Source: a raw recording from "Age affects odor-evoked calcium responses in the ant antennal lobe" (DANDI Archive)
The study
The authors image odour responses in the antennal lobe of living clonal raider ants (Ooceraea biroi) and ask whether odour coding differs between young, nurse-like ants (about two weeks old) and older, forager-like ants (about two months old). Stimuli are five general odorants, two alarm pheromones or paraffin oil solvent; odours are at 3% or 48%.

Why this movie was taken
It is one of many recordings in that comparison, not chosen for what it shows. A 20-day-old worker (clonal line B; ie1-DsRed, ObirOrco-QF2, 15xQUAS-GCaMP6s) is given 48% 4-methyl-3-heptanol, an alarm pheromone, triggered from 2.4 to 7.4 s. GCaMP6s reports calcium in Orco-positive olfactory sensory axons in the glomeruli. Right lobe; up is lateral, right is anterior (the picture may be rotated or mirrored). Top: mean of 4 planes, 25-70 µm deep; bottom: 85-130 µm. Left: fluorescence; right: dF/F against the first 3 volumes (dark grey none, brighter a rise, black a fall). 40 two-photon volumes, 1.21 s apart, 0-47.18 s; 0.385 µm per pixel. Only 8 of 33 planes are used, so some glomeruli are missed. Planes are aligned in x and y only: depth shifts can cause flicker or mottling, and bleaching slow dimming. The rows have different contrast.

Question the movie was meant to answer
Does calcium in the glomeruli change around the odour, and if so where, when and in which direction?

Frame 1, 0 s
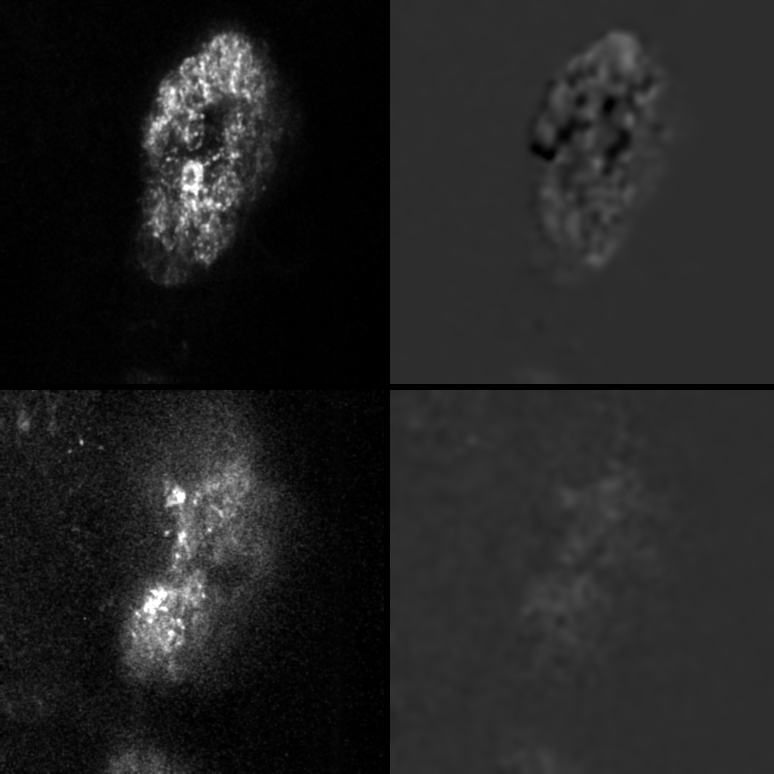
The antennal lobe is the ant's first olfactory relay. Sensory neurons in the antenna, each generally expressing one odorant receptor with the co-receptor Orco, send axons here, and axons sharing a receptor converge on one glomerulus. In ants this map holds hundreds of glomeruli. When an odorant opens the receptor channels, spikes reach the axon terminals and calcium enters, driving transmitter release onto projection neurons and local interneurons; GCaMP6s in the Orco-positive axons reports that presynaptic calcium, with a decay of a second or more. The experiment asks which glomeruli the alarm pheromone 4-methyl-3-heptanol recruits. In an ant colony, alarm signals need a fast, unambiguous readout, so the input could be confined to few glomeruli, though 48% is a strong dose.

The lobe is now at rest, 2.4 s before the trigger. Its axon terminals already glow, filling a dense, granular superficial neuropil with one bright ring-like glomerulus near its middle, and two deeper clusters joined by a narrow bright strand; this reflects indicator expression plus resting calcium. The dark and pale mottling in the superficial dF/F is probably a depth shift within the baseline volumes rather than inhibition, and the deep axons sit only marginally above baseline.

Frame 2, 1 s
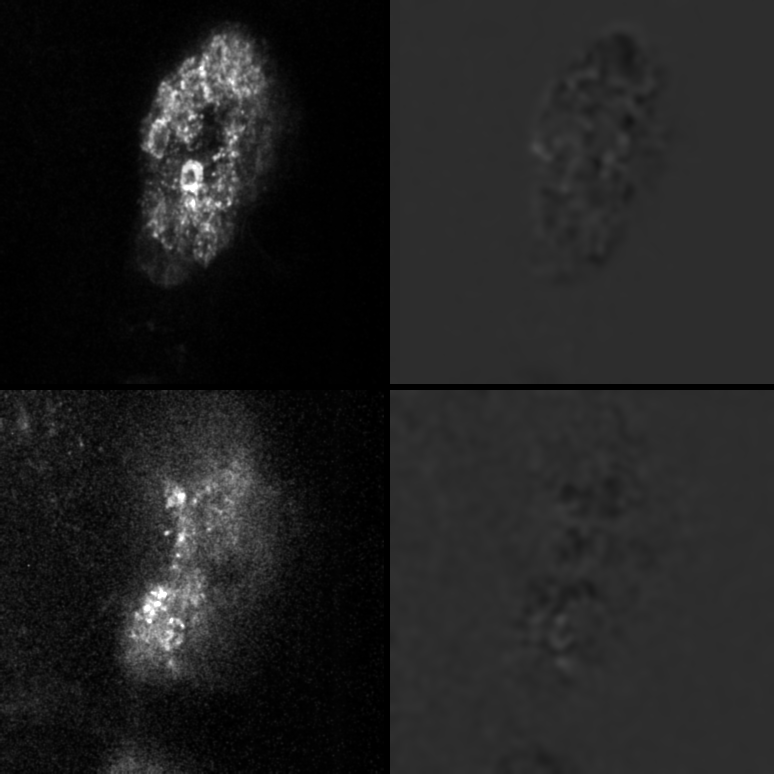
The lobe is still at rest, with the odour more than a second away, and no glomerulus shows a calcium change I would trust. The strong superficial mottling has nearly flattened. The darkest patch at 0 s, on the neuropil's edge, lies where a ring-shaped glomerulus is now sharply outlined, so those terminals were probably out of the imaged planes rather than inhibited, which supports the depth-shift reading. This volume also belongs to the three-volume baseline, so some flatness is built in.

The central glomerulus is now a cleaner ring, and small rings resolve in the lower deep cluster, where the faint light and dark dF/F pairs fit the same shift. The hollow shape suggests that Orco-positive axons end mainly in a glomerulus's outer shell; in honeybees, sensory axons favour this cortex while the core holds mostly other neurites. A real response should therefore brighten a whole glomerular outline and persist across volumes.

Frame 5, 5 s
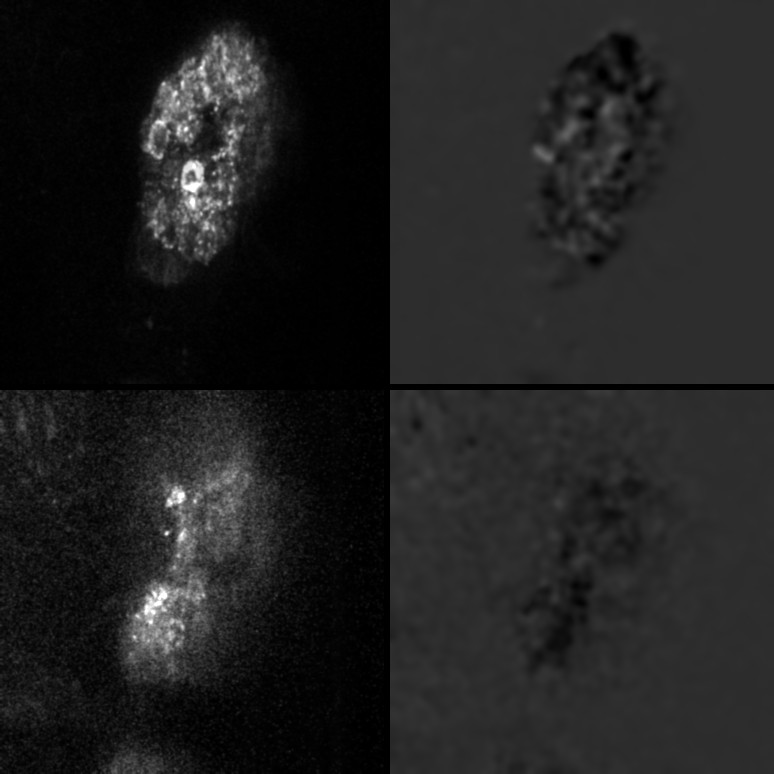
No glomerulus has clearly answered the alarm pheromone yet, about 2.4 s after the trigger. Odorant receptor channels act within a fraction of a second, so either the odour has only just reached the antenna, the responding glomeruli lie outside the sampled planes, or their input is too weak to see here.

Signal instead falls: the superficial neuropil is increasingly mottled dark, and the lower deep cluster darkens steadily, with its ring-shaped glomerulus about 15% below baseline. Odour-driven GABAergic interneurons can suppress sensory terminals in flies, so real inhibition is possible. But the fall had begun by the trigger and is shared by both depths, which fits early bleaching or a small depth shift better. The deep ring dims while keeping the outline it had at rest, so its terminals have not left the imaged planes. The brightest rise, a short streak beside the edge glomerulus, does not trace its ring, and that border was already pale at the trigger. The central ring keeps its outline, with no distinct rise.

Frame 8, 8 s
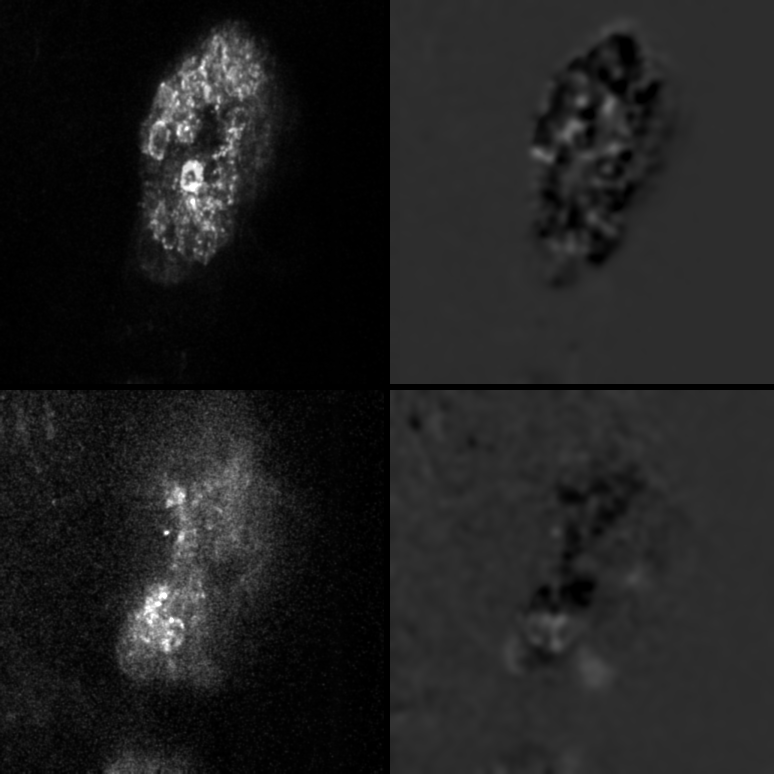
A few deep glomeruli are beginning to answer the alarm pheromone, with calcium rising in their sensory terminals. A diffuse patch on the lower cluster's flank leads at 6 s and stands about 14% above baseline at 8 s, perhaps a glomerulus lying just outside a sampled plane. In the cluster itself the earlier darkening reverses at 7 s, and curved terminal arcs climb from about 14% below baseline to 7% above it by 8 s. The start, roughly 4 s after the trigger, is late for receptor channels, so the odour probably reaches the antenna slowly; two other recordings with this odour and trigger also begin at about 6-8 s.

Movement explains the rise less well. The arcs brighten along an outline already present at rest, with no sudden rearrangement of the tissue around them, and another trial of this odour in the same ant raises the same group of places. Terminals just above the arcs and the upper deep cluster darken meanwhile, which drift, bleaching or lateral inhibition could each produce. The superficial mottling also deepens, but no glomerulus there brightens as a whole, and the central ring stays within a few percent of baseline.

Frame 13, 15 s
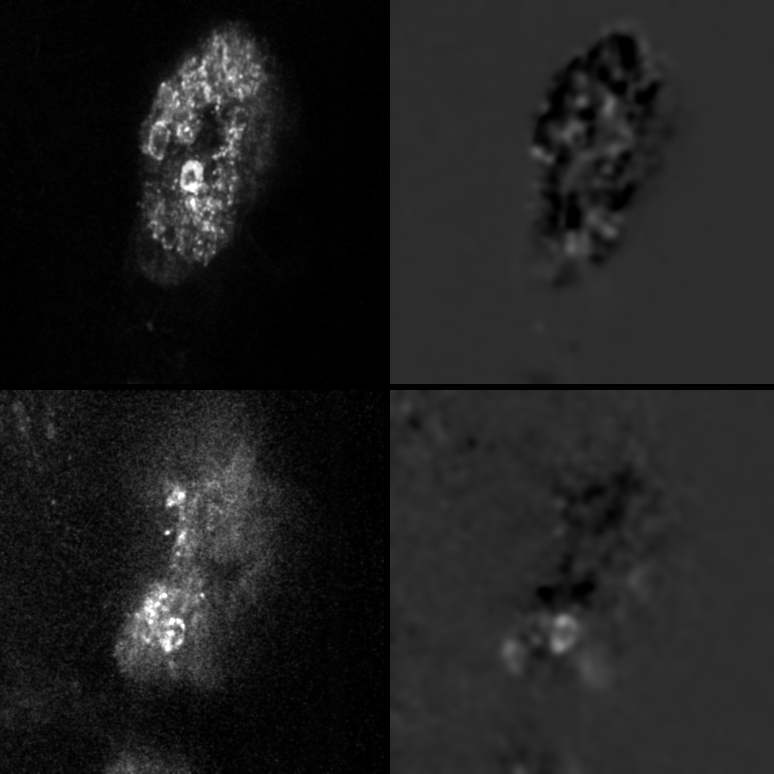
Calcium is now clearly raised in the sensory terminals of one deep glomerulus: the scattered arcs consolidate into a closed ring that peaks about 37% above baseline at 12-13 s and stands near 28% at 15 s. The patch on the cluster's other flank reaches about 20%, while the diffuse patch peaks near 17% at 12 s and slips to 13%. In the superficial neuropil a small patch lying directly over the deep ring also rises, by about 25% at 10-12 s, so input may reach a neighbouring glomerulus or the top of the same one. Such a restricted pattern suits input through a few receptor types.

The ring brightens for about 5 s after the trigger ends, which slow odour clearance would allow. Prolonged calcium is also known in fly sensory terminals, where a 5 s odour adds a delayed component from intracellular stores [PMC3226658]; whether ants do the same is a guess. The ring keeps its resting outline as it brightens, so depth movement is probably a minor contributor, though it may account for the mottling and for part of the dark terminals above the ring. The central ring shows no response.

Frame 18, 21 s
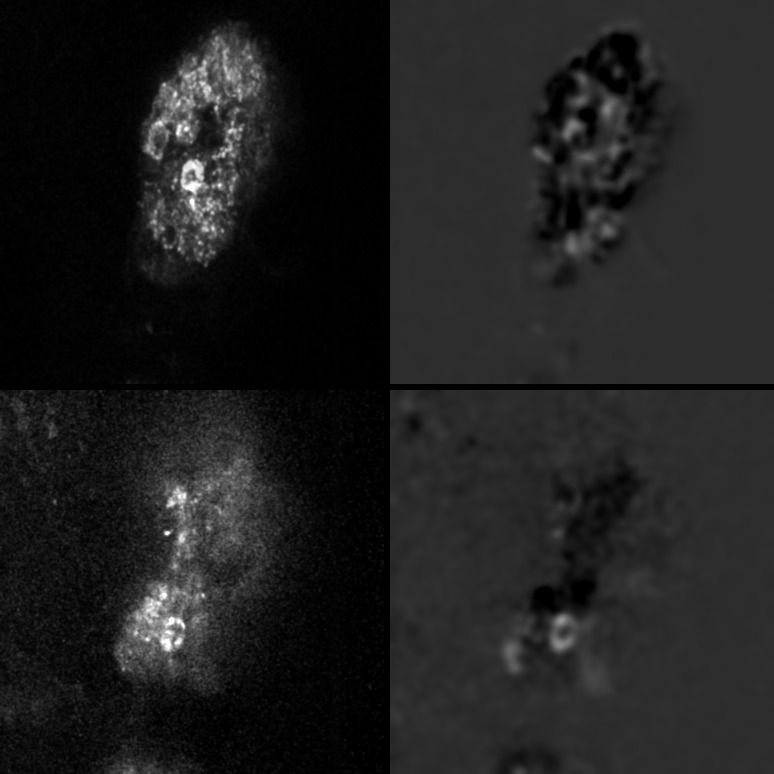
The deep ring glomerulus recovers only partly, more than 13 s after the trigger ended: its terminals fade from a peak of about 37% to roughly 25% above baseline and then hold. Its core fades faster than its shell, leaving a crisper hollow outline, as expected if responding axon endings lie mainly in the shell, although a small depth change could add to it. The diffuse flank patch falls slowly from about 17% to 11%, while the other flank and the superficial patch over the ring stay raised by about 20%.

Such a slow, shared plateau suggests that odour lingers at the antenna or that calcium clears slowly after a strong dose; in flies, intense odours evoke sensory responses that outlast the pulse [PMC4994068]. A long response does not by itself mean displacement, since the same ant's trial with 4-methyl-3-heptanone also keeps this region raised at 21 s. The terminals just above the ring darken further with no recovery, which is unlike brief GABAergic inhibition and fits bleaching or drift. The superficial mottling persists, and the central ring is unchanged.

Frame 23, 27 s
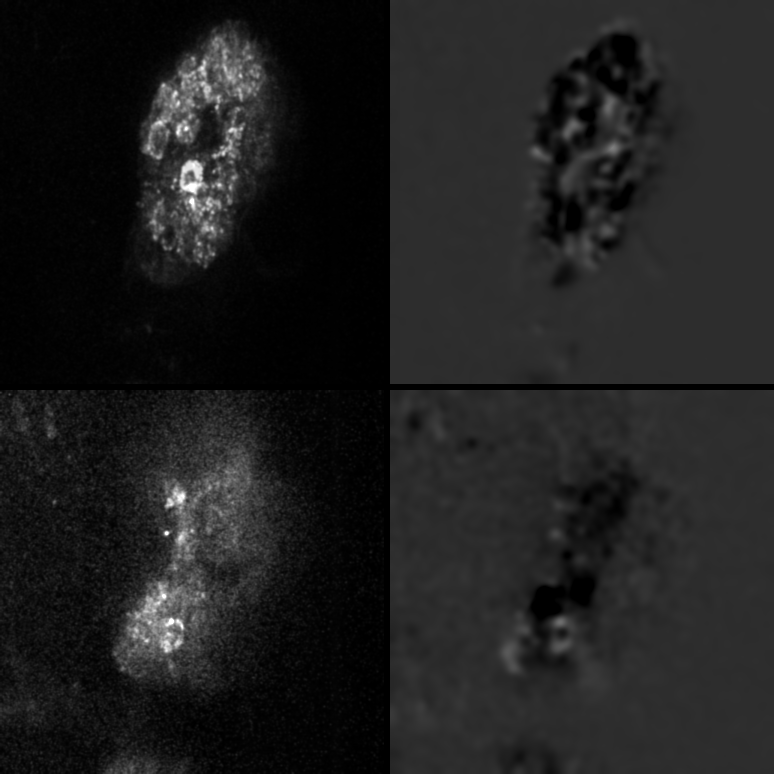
The deep glomeruli are recovering: the ring falls from about 26% above baseline at 21 s to 6% at 27 s, with its largest drop between 22 and 23 s. The diffuse flank patch sinks from 11% to 6%, and the superficial patch over the ring from about 21% to 6% over the same volumes; the other flank falls more slowly, to about 15%. Several separate places declining together suggests their sensory terminals are clearing calcium as pheromone leaves the antenna, though nothing here reports the odour itself.

Part of the fall is shared dimming, because the deep axons as a whole lose several percent meanwhile. Against the rest of its cluster the ring still stands about a quarter brighter than at rest, so its response is fading rather than finished. The core turns darker than the shell, which may be a small depth change. The dark terminals above the ring extend toward it without recovering. The superficial neuropil keeps its mottling, and its central ring still shows no response.

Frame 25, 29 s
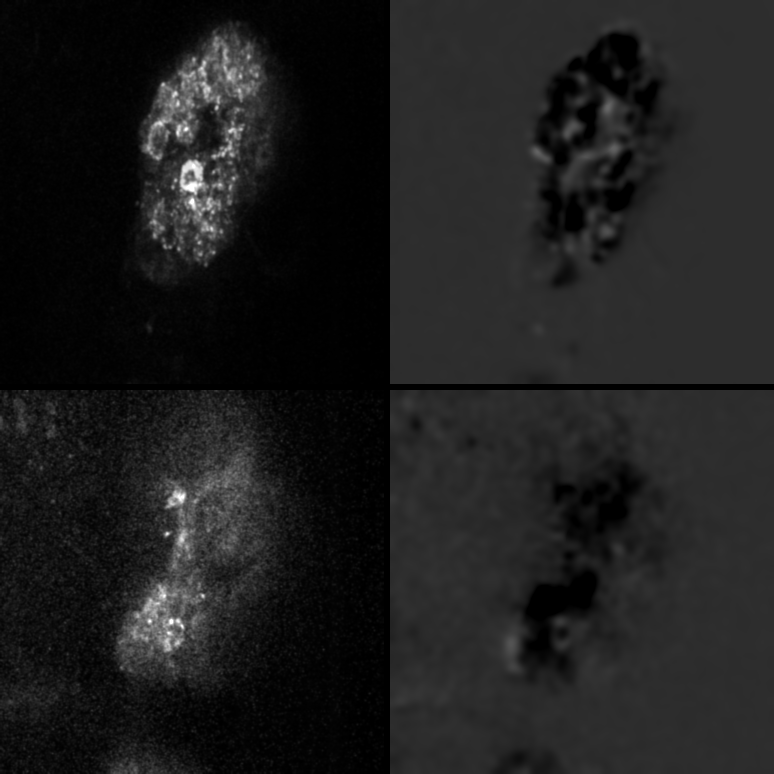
The deep ring glomerulus drops just below its starting level by 29 s, more than 20 s after the trigger ended, but the axons around it fall further. In the lower cluster the two dark groups above the ring merge and the loss spreads along its side, and the upper deep cluster darkens too. Against the rest of its cluster the ring is still about a fifth brighter than at rest, and its outline keeps the shape it had at its peak, so some of its calcium response may remain beneath a shared dimming.

The latest drop is sudden and common: the deep axons lose about 6% of baseline in one volume, and the superficial neuropil dims slightly with them. Broad GABAergic suppression is unlikely, since nothing in the stimulus would start it this late. A small movement of the ant's brain is more likely, on top of gradual bleaching. The rise on the cluster's other flank survives but weakens in the same volume, and the superficial central ring shows no response.

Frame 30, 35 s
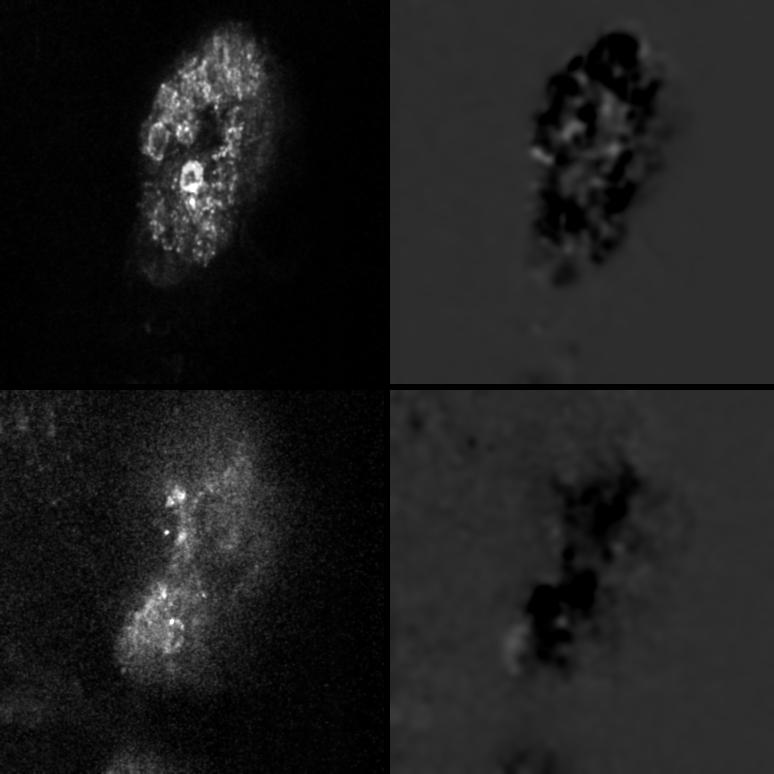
The deep ring glomerulus has come back into step with its neighbours by 35 s, almost 28 s after the trigger ended. Its signal sinks from about 8% to 18% below the starting level, yet that now matches the dimming of the rest of the cluster, so its sensory terminals are probably back at resting calcium under a shared loss of signal.

The loss also deepens along the narrow strand joining the two clusters, which appears as a beaded dark line from about 30 s. If the strand is an axon bundle, as its shape suggests, this argues against GABAergic suppression, which acts mainly on terminals inside glomeruli; bleaching and axons slipping out of the imaged planes explain it better. Beside the ring the loss lifts slightly at 33-34 s and returns at 35 s, while the flank rise strengthens at 30-31 s and weakens again. Such small reversals, with no new odour, suggest depth movements, perhaps from the ant. The superficial central ring holds without a response.

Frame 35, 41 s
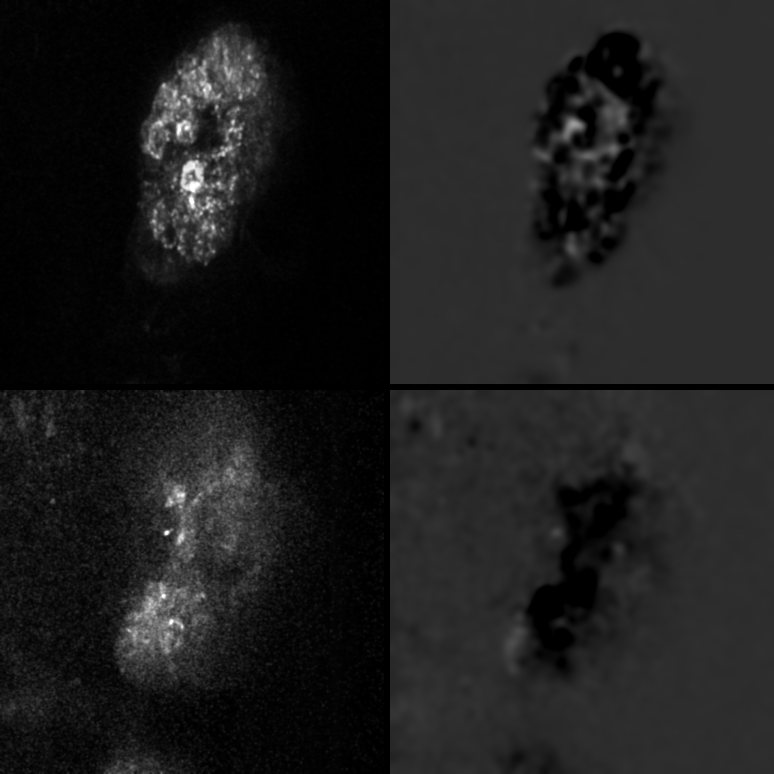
The deep sensory axons settle further below their starting level, more than 33 s after the trigger ended, and the ring glomerulus now dims with the rest of its cluster, at about 23% down. Dark patches in the upper cluster join up and the connecting strand turns from beaded to nearly continuous by 41 s, while the ring, reduced mainly to an arc in the raw fluorescence, keeps only a trace of pale signal. Small bright spots persist beside the strand and a pale patch sits at the upper cluster's tip, so gains flank the losses as they would if axons were sliding through the imaged planes while bleaching continues.

The superficial neuropil also rearranges. A small glomerulus beside the edge glomerulus brightens again from about 36 s to nearly 30% above baseline; it had been raised by 20-25% for much of 7-25 s and had dipped in between. Meanwhile the edge glomerulus loses its closed outline by 41 s and the central ring's hollow core partly fills. Slow drift in depth probably explains all three, since late pheromone input would not reshape outlines, though spontaneous activity in that one small glomerulus cannot be excluded.

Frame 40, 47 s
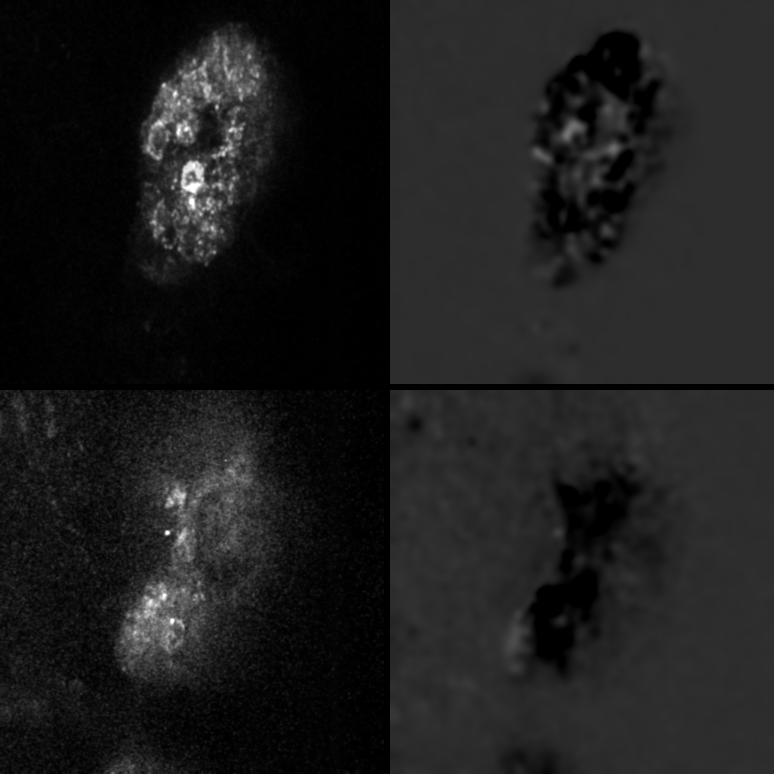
The alarm pheromone response is over by the end of the recording, almost 40 s after the trigger ended, and the deep sensory axons are left dimmer than they began. The ring glomerulus sits about 24% below its starting level, the same as the deep axons overall, so its terminals have most likely returned to rest beneath a shared loss rather than been inhibited. Its outline is still faintly visible, and the pale trace in it flickers before fading.

This loss has no odour-like time course. The superficial neuropil ends about 16% down, and another ant given ethanol dims by a similar amount at both depths, so bleaching and slow depth drift are enough to account for it. The pale edge on the lower cluster's flank strengthens slightly at 44-45 s and weakens again, too briefly to be an event. In the superficial neuropil the edge glomerulus regains its outline, the central ring's core reopens and the small neighbour dims from 45 s, so those changes were probably reversible drift.

The sampled planes cannot show whether other glomeruli were recruited.

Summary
Orco-positive sensory axons carry odour input from the antenna into antennal lobe glomeruli, where GCaMP6s reports their terminal calcium. The terminals glowed at rest (0-1 s), with the superficial central ring glomerulus brightest; the mottling at 0 s probably came from a depth shift. No glomerulus clearly answered within about 2.4 s of the trigger. From 6-8 s a small group of places in and around the lower deep cluster rose: a diffuse patch on one flank, then arcs that closed into one ring glomerulus, and a patch on the other flank. The ring peaked about 37% above baseline at 12-13 s, held near 25% to 21 s and fell back to baseline by about 27-28 s. A small superficial patch over the ring rose from 10 s and faded with it. The superficial neuropil otherwise stayed mottled, and its central ring did not respond. The deep axons dimmed throughout, ending about 24% down at 47 s, probably through bleaching and depth drift.

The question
Yes, calcium probably rises in a few deep glomeruli. The clearest is the deep ring glomerulus, from 7-8 s, strongest at 12-13 s and mostly over by 27 s (8, 15, 21 and 27 s frames), with weaker rises on both flanks (about 17% and 20%) and in the superficial patch above it (about 25%). The start comes about 4 s after the trigger, and the rise outlasts it by some 20 s. Movement alone explains this poorly: the ring brightens along its resting outline, and another trial of this odour in the same ant raises the same group of places with a similar course. Ethanol in another ant gave no such deep rise, though its planes differ. The later deep decrease (35 and 47 s) is clear as signal loss but doubtful as inhibition, because similar dimming follows ethanol and the ring ends level with its neighbours. Superficially, most of the mottling is uninterpretable. With 8 of 33 planes, input elsewhere cannot be excluded.

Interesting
1. The same region, probably the same glomerulus, answers both alarm pheromones. In this ant, 4-methyl-3-heptanone raised a ring-shaped glomerulus at the matching place by about 95%, from about 5 s, against 37% here and 50-60% in another 4-methyl-3-heptanol trial. Both compounds come from the ant's head and each triggers alarm [PMC9941220], so a shared input channel would make sense. Confidence is moderate, because the match rests on position and shape. Interleaved trials with every plane and lower doses would test it.

2. The response is slow and long. Slow odour delivery and clearance may explain most of it; in flies, a 5 s odour also adds a delayed calcium component from stores in sensory terminals [PMC3226658]. The timing is fairly certain, the cause is not. Measuring odour at the antenna alongside the imaging would separate them.

3. Several glomeruli look hollow, and the deep ring's core fades sooner than its shell. Sensory terminals may occupy the shell and leave the core to other neurites. I am fairly sure of the appearance and moderately sure of this meaning. Co-labelling sensory axons, projection neurons and synapses would test it.

4. The central ring outshines its neighbours yet stays within a few percent of baseline while the superficial neuropil loses about 16%. It may have denser axons, stronger indicator expression or higher resting calcium. A calcium-insensitive reporter under the same Orco driver would separate expression from calcium.

